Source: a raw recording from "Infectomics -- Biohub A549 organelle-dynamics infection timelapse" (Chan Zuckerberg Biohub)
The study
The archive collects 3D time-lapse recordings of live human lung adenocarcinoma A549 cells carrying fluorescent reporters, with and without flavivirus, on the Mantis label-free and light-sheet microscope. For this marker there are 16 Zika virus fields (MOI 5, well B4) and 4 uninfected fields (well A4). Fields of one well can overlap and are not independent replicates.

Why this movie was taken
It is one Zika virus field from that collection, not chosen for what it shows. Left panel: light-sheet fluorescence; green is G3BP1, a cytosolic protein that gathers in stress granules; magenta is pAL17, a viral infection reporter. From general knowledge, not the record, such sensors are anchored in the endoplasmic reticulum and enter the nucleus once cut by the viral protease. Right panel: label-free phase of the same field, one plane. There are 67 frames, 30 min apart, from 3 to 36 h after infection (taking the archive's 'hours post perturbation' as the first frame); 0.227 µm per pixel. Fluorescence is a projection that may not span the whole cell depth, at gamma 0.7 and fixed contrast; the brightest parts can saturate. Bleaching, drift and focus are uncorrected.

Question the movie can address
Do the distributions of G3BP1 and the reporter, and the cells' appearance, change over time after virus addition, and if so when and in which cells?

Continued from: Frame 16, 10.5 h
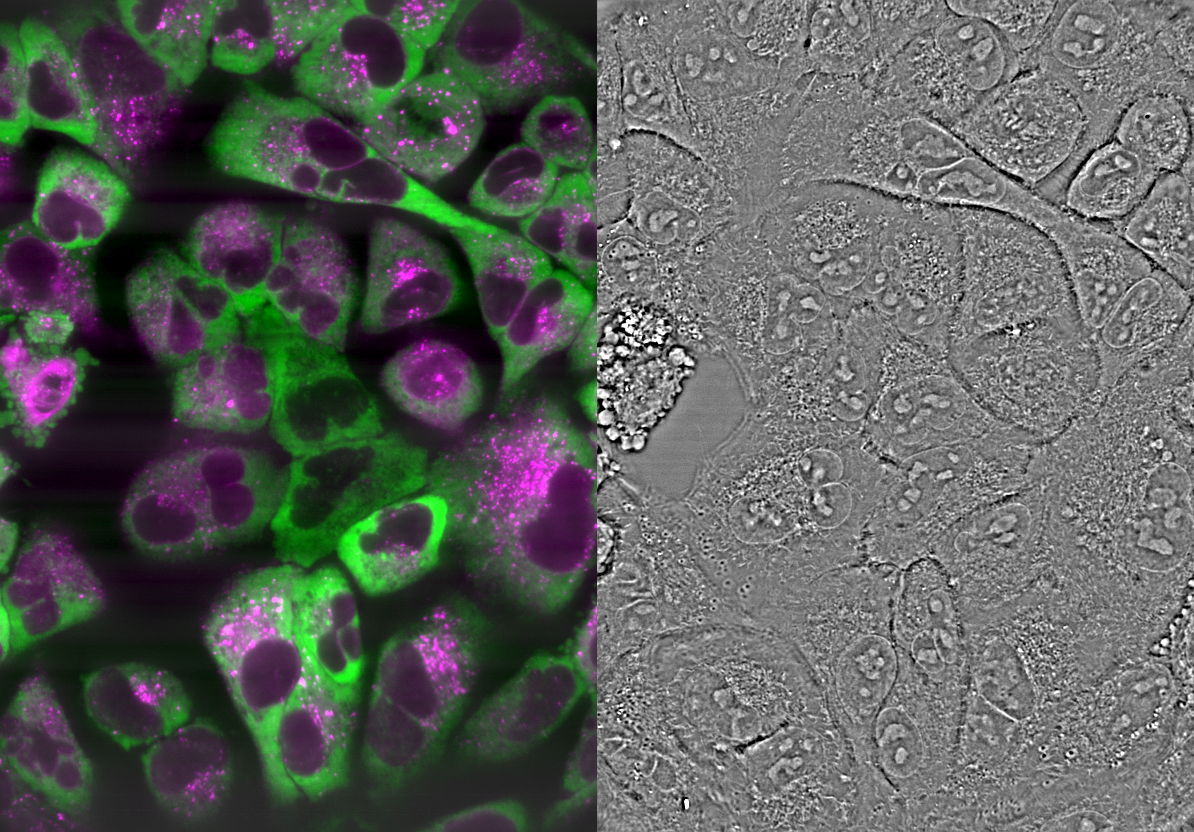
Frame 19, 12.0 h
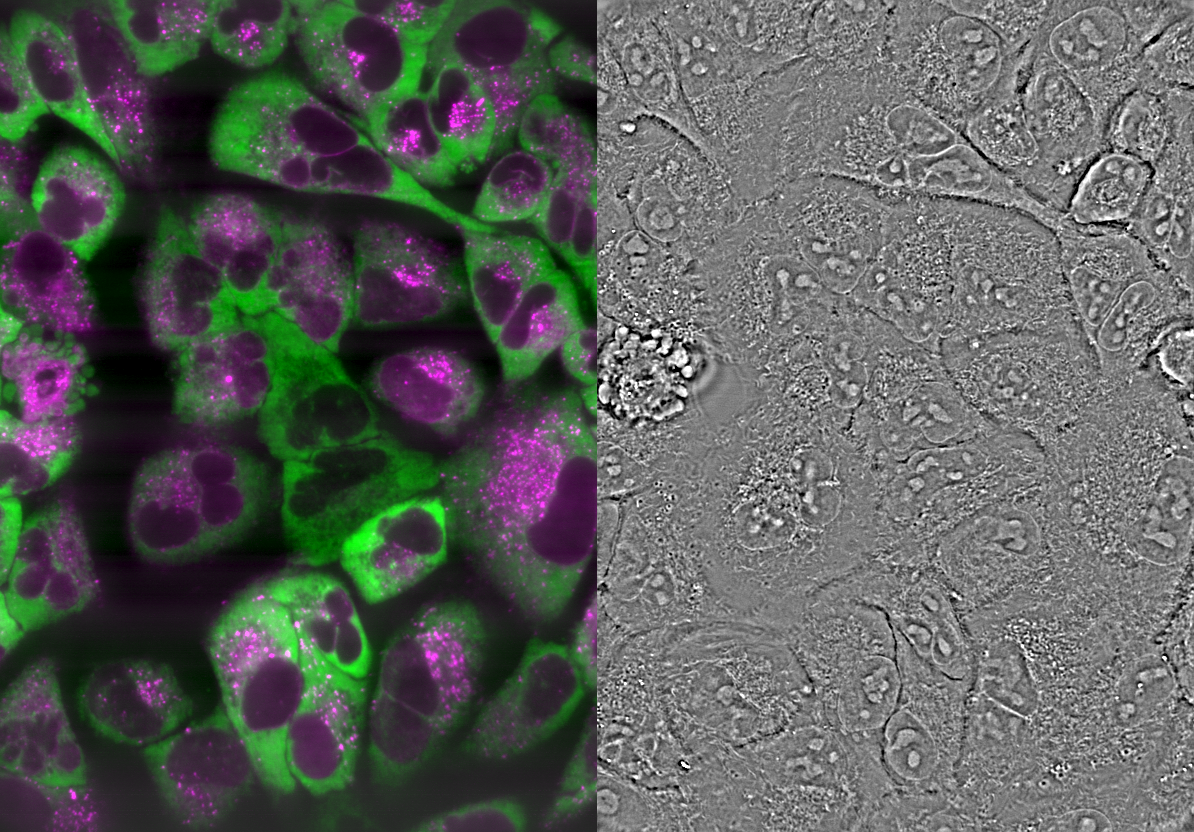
The cell above the migrating cell's tail completes mitosis, so division still succeeds 12 h after virus addition. It was round and refractile at 11 h, with reporter puncta beside its chromosomes. By 11.5 h it had become two daughters, and by 12 h both have spread around re-formed nuclei that exclude G3BP1. Puncta overlie one nucleus, probably inherited membrane rather than cleaved reporter.

The elongated cell's lower daughter gives an ambiguous answer to the earlier question. As its nucleus enlarges, the central puncta move to one side, so membrane over the nucleus probably explains part of the 10.5 h signal. A smooth nuclear haze remains somewhat above its sister's, but it does not clearly rise, which fits enclosed soluble reporter as well as weak protease activity.

In the sick cluster, the reporter-bright cell rounds up within a collar of G3BP1-containing blebs. Its reporter rings a darker centre, arguing against simple nuclear entry. Neighbours spread into the remaining gap beside it. Elsewhere G3BP1 stays diffuse.

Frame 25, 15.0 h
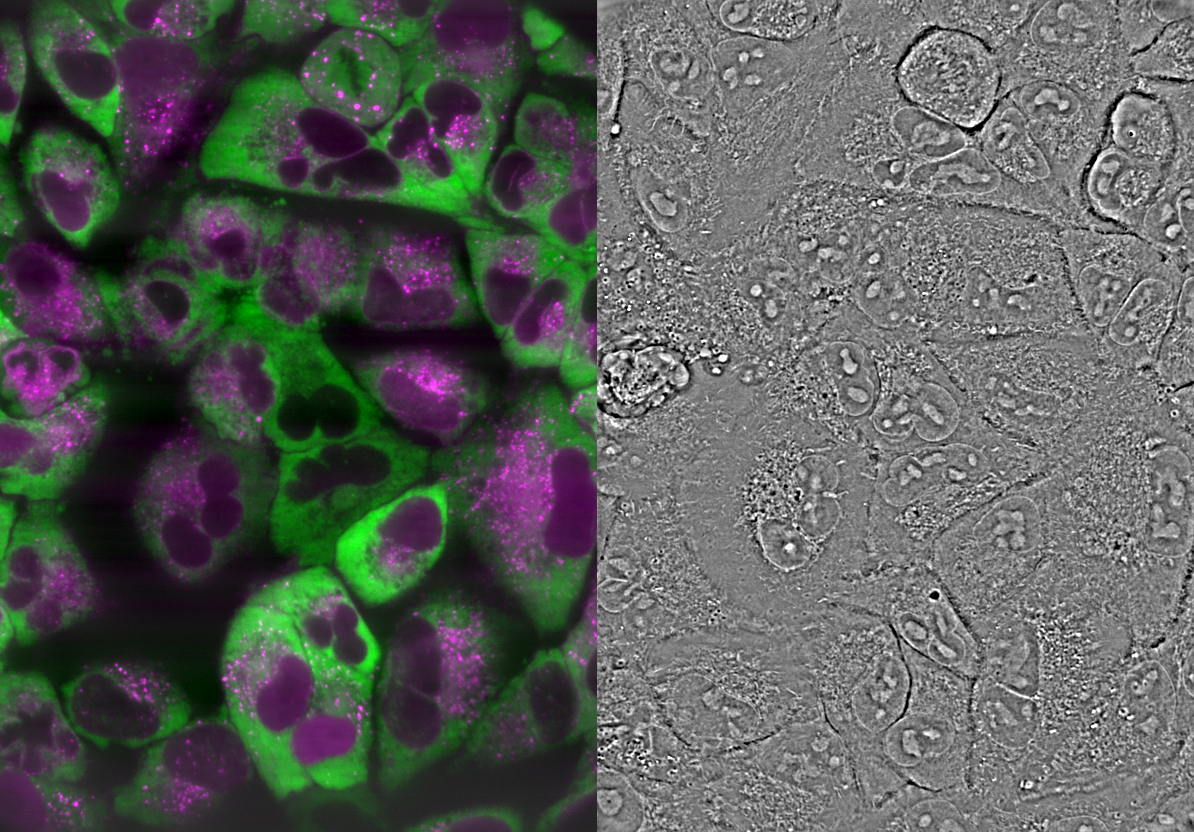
Viral protease activity is probably becoming detectable in a few cells. In the lower G3BP1-rich cluster, two neighbouring interphase nuclei gain smooth reporter. The lower one leads: its rise is gradual, first measurable at about 11 h, and by 15 h its reporter has roughly doubled; the upper one follows weakly from about 14 h. Neither cell divides and both nuclei still exclude G3BP1, so release of reporter from the ER followed by import fits better than mixing in mitosis or a leaky envelope. The bright G3BP1 cell just above and the large upper-left cell rise by about half, and the large right-edge cell begins a small rise. Most other neighbours stay low, so onset is uneven, perhaps reflecting virus dose, replication speed or reporter level.

These cells form no stress granules: G3BP1 remains diffuse, so viral protein production need not trigger visible condensation.

At the upper edge another cell rounds up by 14.5 h and by 15 h has a central chromosome plate with scattered puncta, so division continues. The reporter-bright sick cell loses most of its bleb collar and shrinks around hollow spaces, consistent with advancing death.

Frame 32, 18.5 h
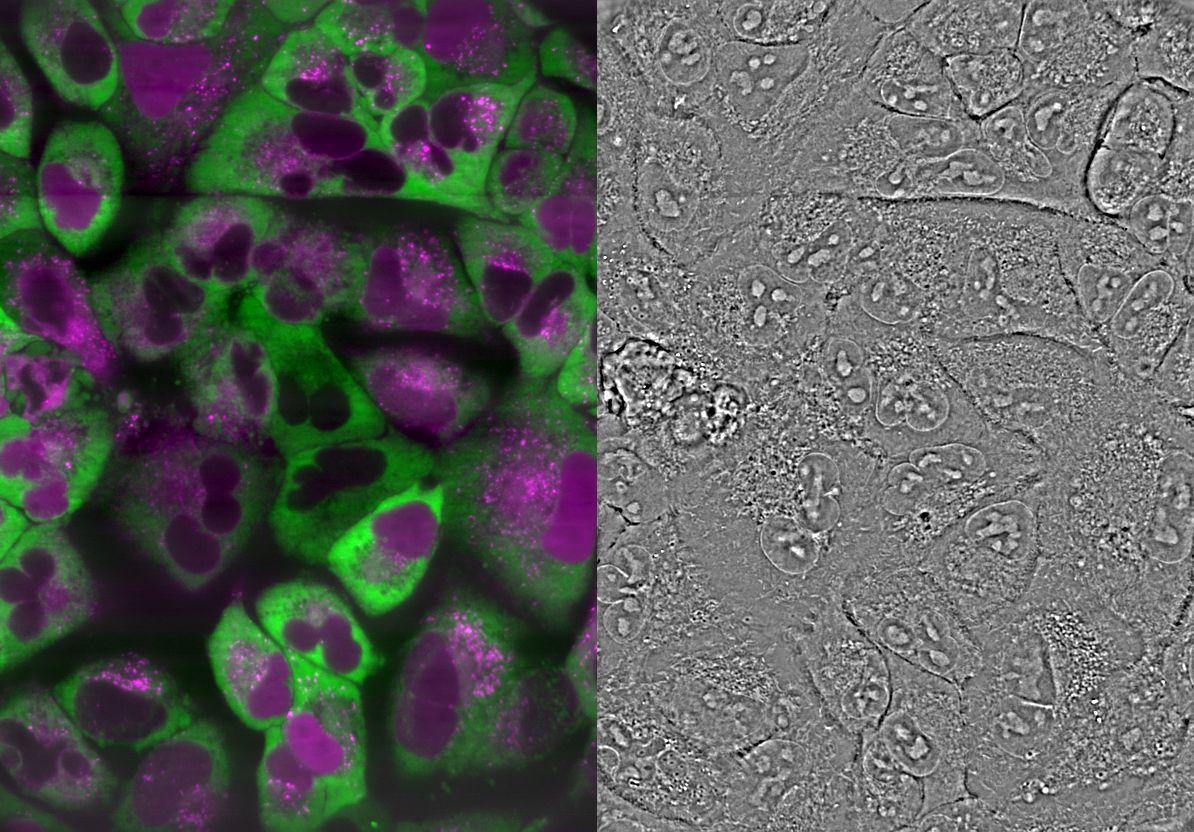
Viral protease activity now probably extends to more cells. Without dividing, the large upper-left cell, the oval cell below it, a multinucleate cell beside the sick cluster and the large right-edge cell all gain smooth nuclear reporter by 18.5 h, and the bright G3BP1 cell's weaker rise strengthens. The oval cell starts only at about 16 h, so onset is spread over hours. Many neighbours remain low, and the two reporter-poor central cells stay dark, as expected if they cannot report.

In the lower cluster, the upper reporter-positive cell divides. Its nucleus empties of reporter by 16.5 h as its barrier fails, the border is gone by 17 h, and by 17.5 h it forms two blebbing, rounded daughters. Their re-formed nuclei hold reporter again by 18.5 h, consistent with soluble, importable fragments. By contrast, the upper-edge cell divides by 15.5 h and its daughters' nuclei stay low, so mitosis alone need not load the nucleus. Detectable protease activity therefore does not prevent division.

G3BP1 still forms no granules. Small G3BP1-free holes appear in some bright cytoplasm, possibly vacuoles or swollen membranes. The sick cluster breaks into granular fragments.

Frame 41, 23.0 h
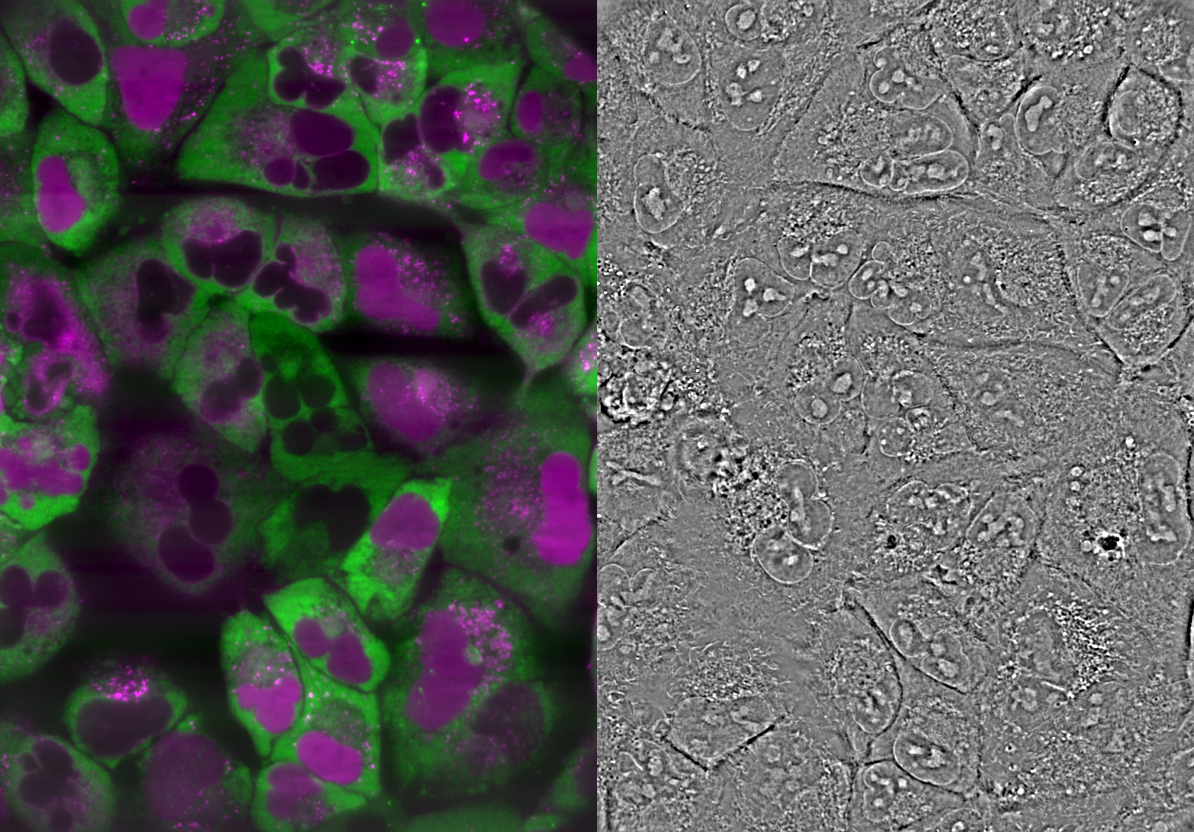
Some cells now briefly form what are probably stress granules, the first clear G3BP1 condensation here. Scattered G3BP1 foci appear along the upper edge by 19 to 20 h. In the large right-edge cell, whose nucleus already holds abundant reporter, bright foci fill the cytoplasm at 21.5 h, shrink by 22 h and are gone by 22.5 h. Viral RNA sensing may have briefly stalled translation before it recovered or was suppressed; in other work, dengue-infected Huh7 cells showed a few sporadically oscillating granules (PMC5225315). Most reporter-positive cells show none in these frames, but brief episodes between frames could be missed.

Nuclear reporter also strengthens in the large lower-right cell, the compact upper-right pair and both daughters of the elongated cell, the upper daughter nearly doubling. Neither daughter has divided again, so their gain is no longer ambiguous and protease activity probably keeps spreading.

The upper reporter-poor cell divides: its nuclear border is lost by 20 h, it rounds up by 21 h and splits by 21.5 h, and several nuclear compartments re-form by 23 h. Its infection status remains unknown. The right-edge cell gains vacuole-like spaces, one excluding G3BP1.

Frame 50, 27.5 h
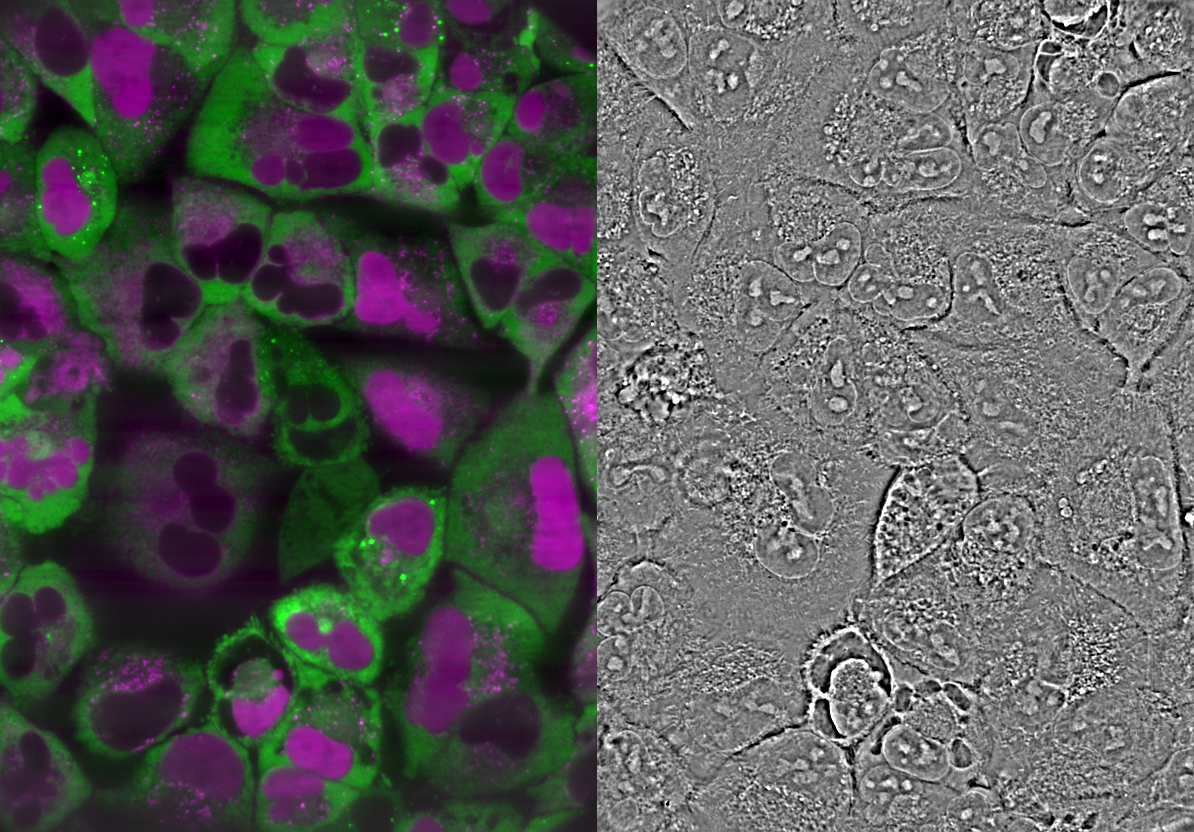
Viral stress now reaches cell structure: two of the protease-positive cells in the lower cluster vacuolate. In the left one, small G3BP1-free holes at 25 h enlarge and merge by 27.5 h into a space that wraps the nucleus and leaves a thin cytoplasmic rim. The nucleus still holds reporter. Zika is known to form ER-derived vacuoles that precede paraptosis-like death in other cells (PMC6971992), so ER swelling is probable here. Similar bubbles appear at the upper right.

G3BP1 condensation also becomes more common. The right-edge cell forms foci again at 25.5 to 26 h and clears them by 27 h, so its probable stress granules cycle. The bright G3BP1 cell instead keeps foci from 24 h, the upper-left oval cell keeps them from 24.5 h, and the upper reporter-poor cell gains small foci at its margin at 26.5 h.

Between 26 and 27 h, the lower reporter-poor cell loses its nuclear barrier. G3BP1 dims and fills the nucleus while the cell contracts, turns refractile and keeps a smooth, intact edge. This fits entry into mitosis better than rupture, although the outline is unusually angular; only a furrow would settle it.

Nuclear reporter also rises in the upper multinucleate cell and a neighbour, so protease activity keeps spreading.

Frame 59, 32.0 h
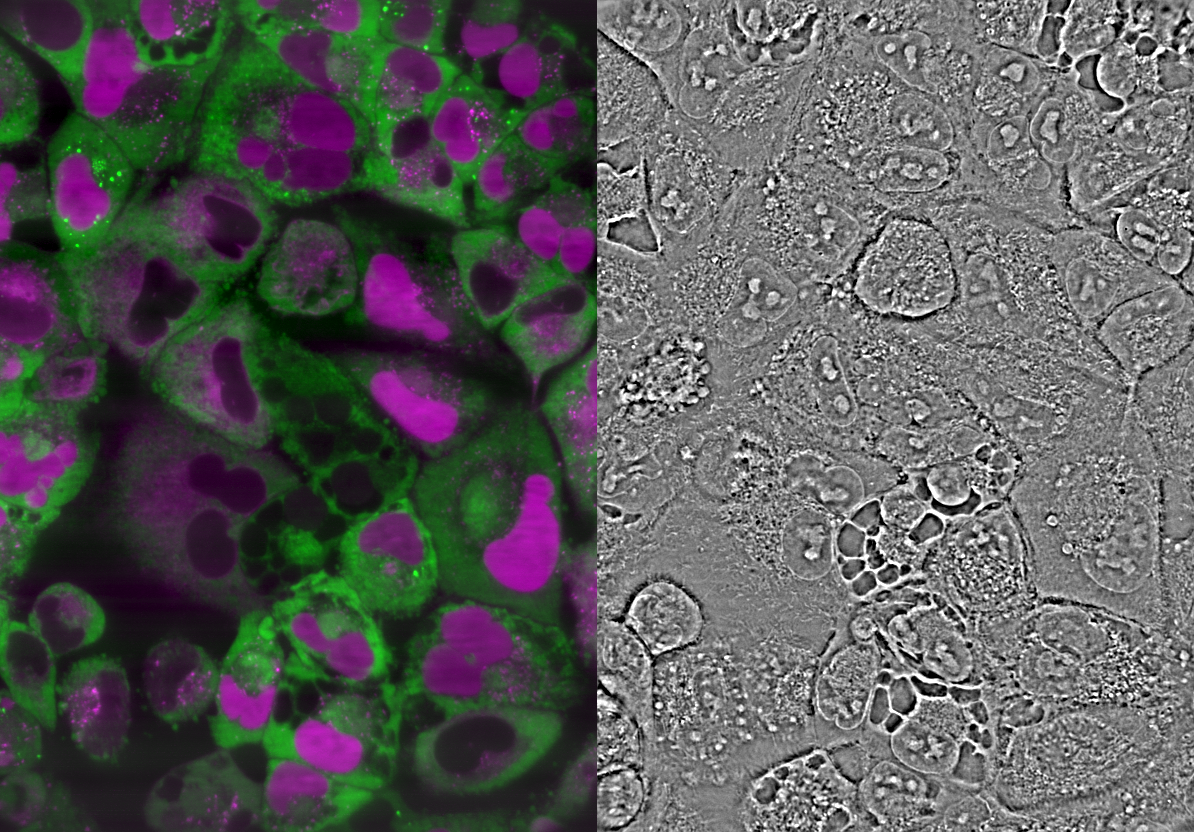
Vacuolation now spreads, including into the reporter-poor cells, while cells with low nuclear reporter keep dividing. The lower reporter-poor cell completes mitosis: by 28 h it has split into two rounded daughters, and by 29 h both re-spread with G3BP1-free compartments. They then fill with vacuoles, leaving G3BP1 in thin strands by 32 h, and the upper reporter-poor cell vacuolates too. Their resemblance to protease-positive neighbours suggests infection that their scant reporter cannot show, though stress without infection is possible.

The protease-positive cell's perinuclear space shrinks at 29 h, refills by 30 h and largely collapses by 31 h while the nucleus keeps its reporter. Such swelling is therefore partly reversible and not immediately lethal; fluid may drain or the compartments rearrange.

Two lower-left cells round up by 30.5 h and divide by 31 to 32 h. A central multilobed cell rounds up and loses its nuclear border by 32 h, probably entering mitosis. A vacuolating lower-edge cell, whose nucleus held moderate reporter, also loses its nuclear border by 32 h, but its swollen, granular look leaves mitosis and early death both open. The bright G3BP1 cell's foci persist to 31 h, then largely fade.

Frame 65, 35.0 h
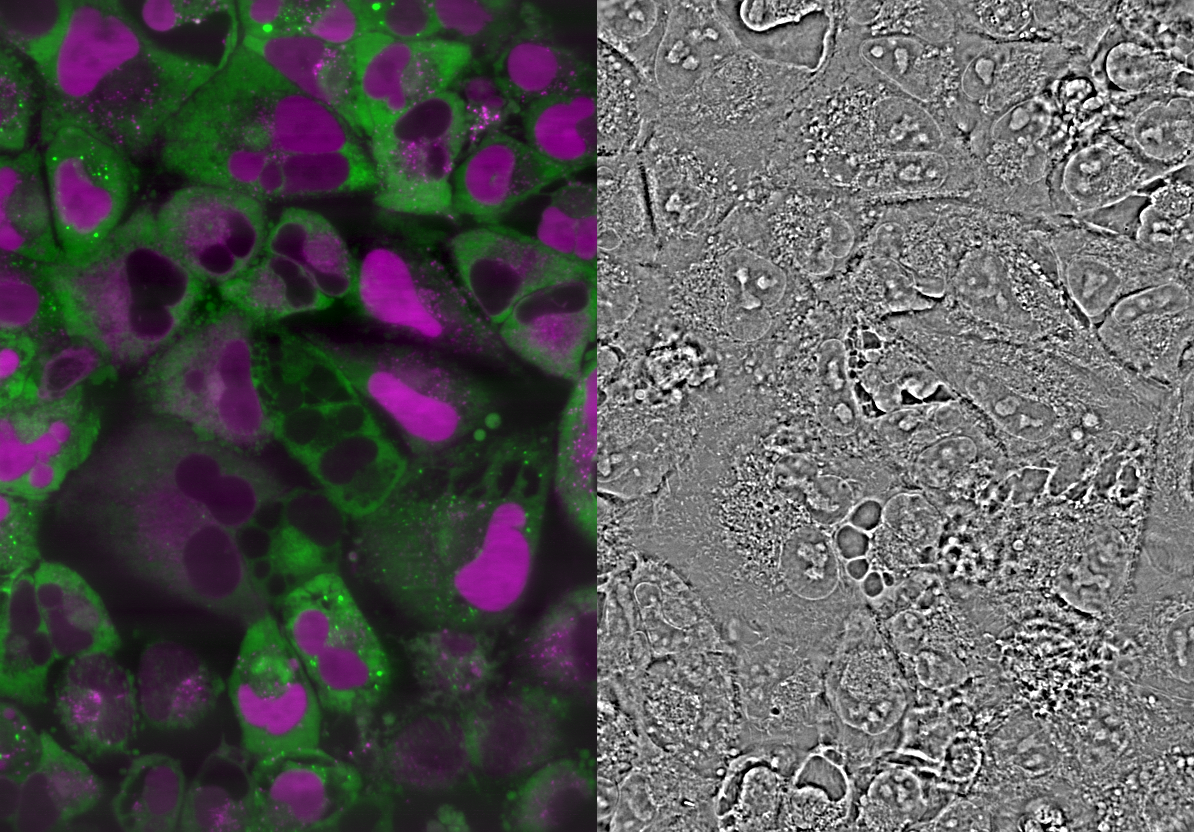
Protease-positive cells now die one after another, making this the most destructive interval so far. The strongly G3BP1-expressing cell beside the vacuolated daughters shrinks and blebs by 32.5 h, then fragments by 33 h. The large lower-right cell shows bright G3BP1 foci at 33 h, retracts and loses cytosolic G3BP1 by 34 h, and leaves a ragged remnant as its nuclear reporter fades. A vacuolated lower-cluster cell empties similarly by 34.5 h. Early blebbing fits apoptosis, while G3BP1 loss suggests membrane rupture; these reporters cannot identify the pathway.

Death is not simply the endpoint of vacuolation. The vacuolated lower-edge cell rounds up by 32.5 h, blebs and pinches at 34 h, and by 35 h is two cells whose nuclei hold reporter, so even a swollen cell with cleaved reporter can finish mitosis. The reporter-poor daughters remain intact, and the lower cluster's binucleate cell loses most of its vacuoles, then gains foci by 34.5 h. The right-edge cell vacuolates from 34 h and by 35 h has dim G3BP1 with small foci, perhaps early failure, though its nucleus retains reporter.

The large low-reporter cell with several nuclear lobes forms scattered G3BP1 foci at 32.5 h that are nearly gone by 34.5 h, so probable stress granules do not require visible nuclear reporter. The central multilobed cell divides by 33 h, confirming mitosis, as does a low-reporter lower-right neighbour.

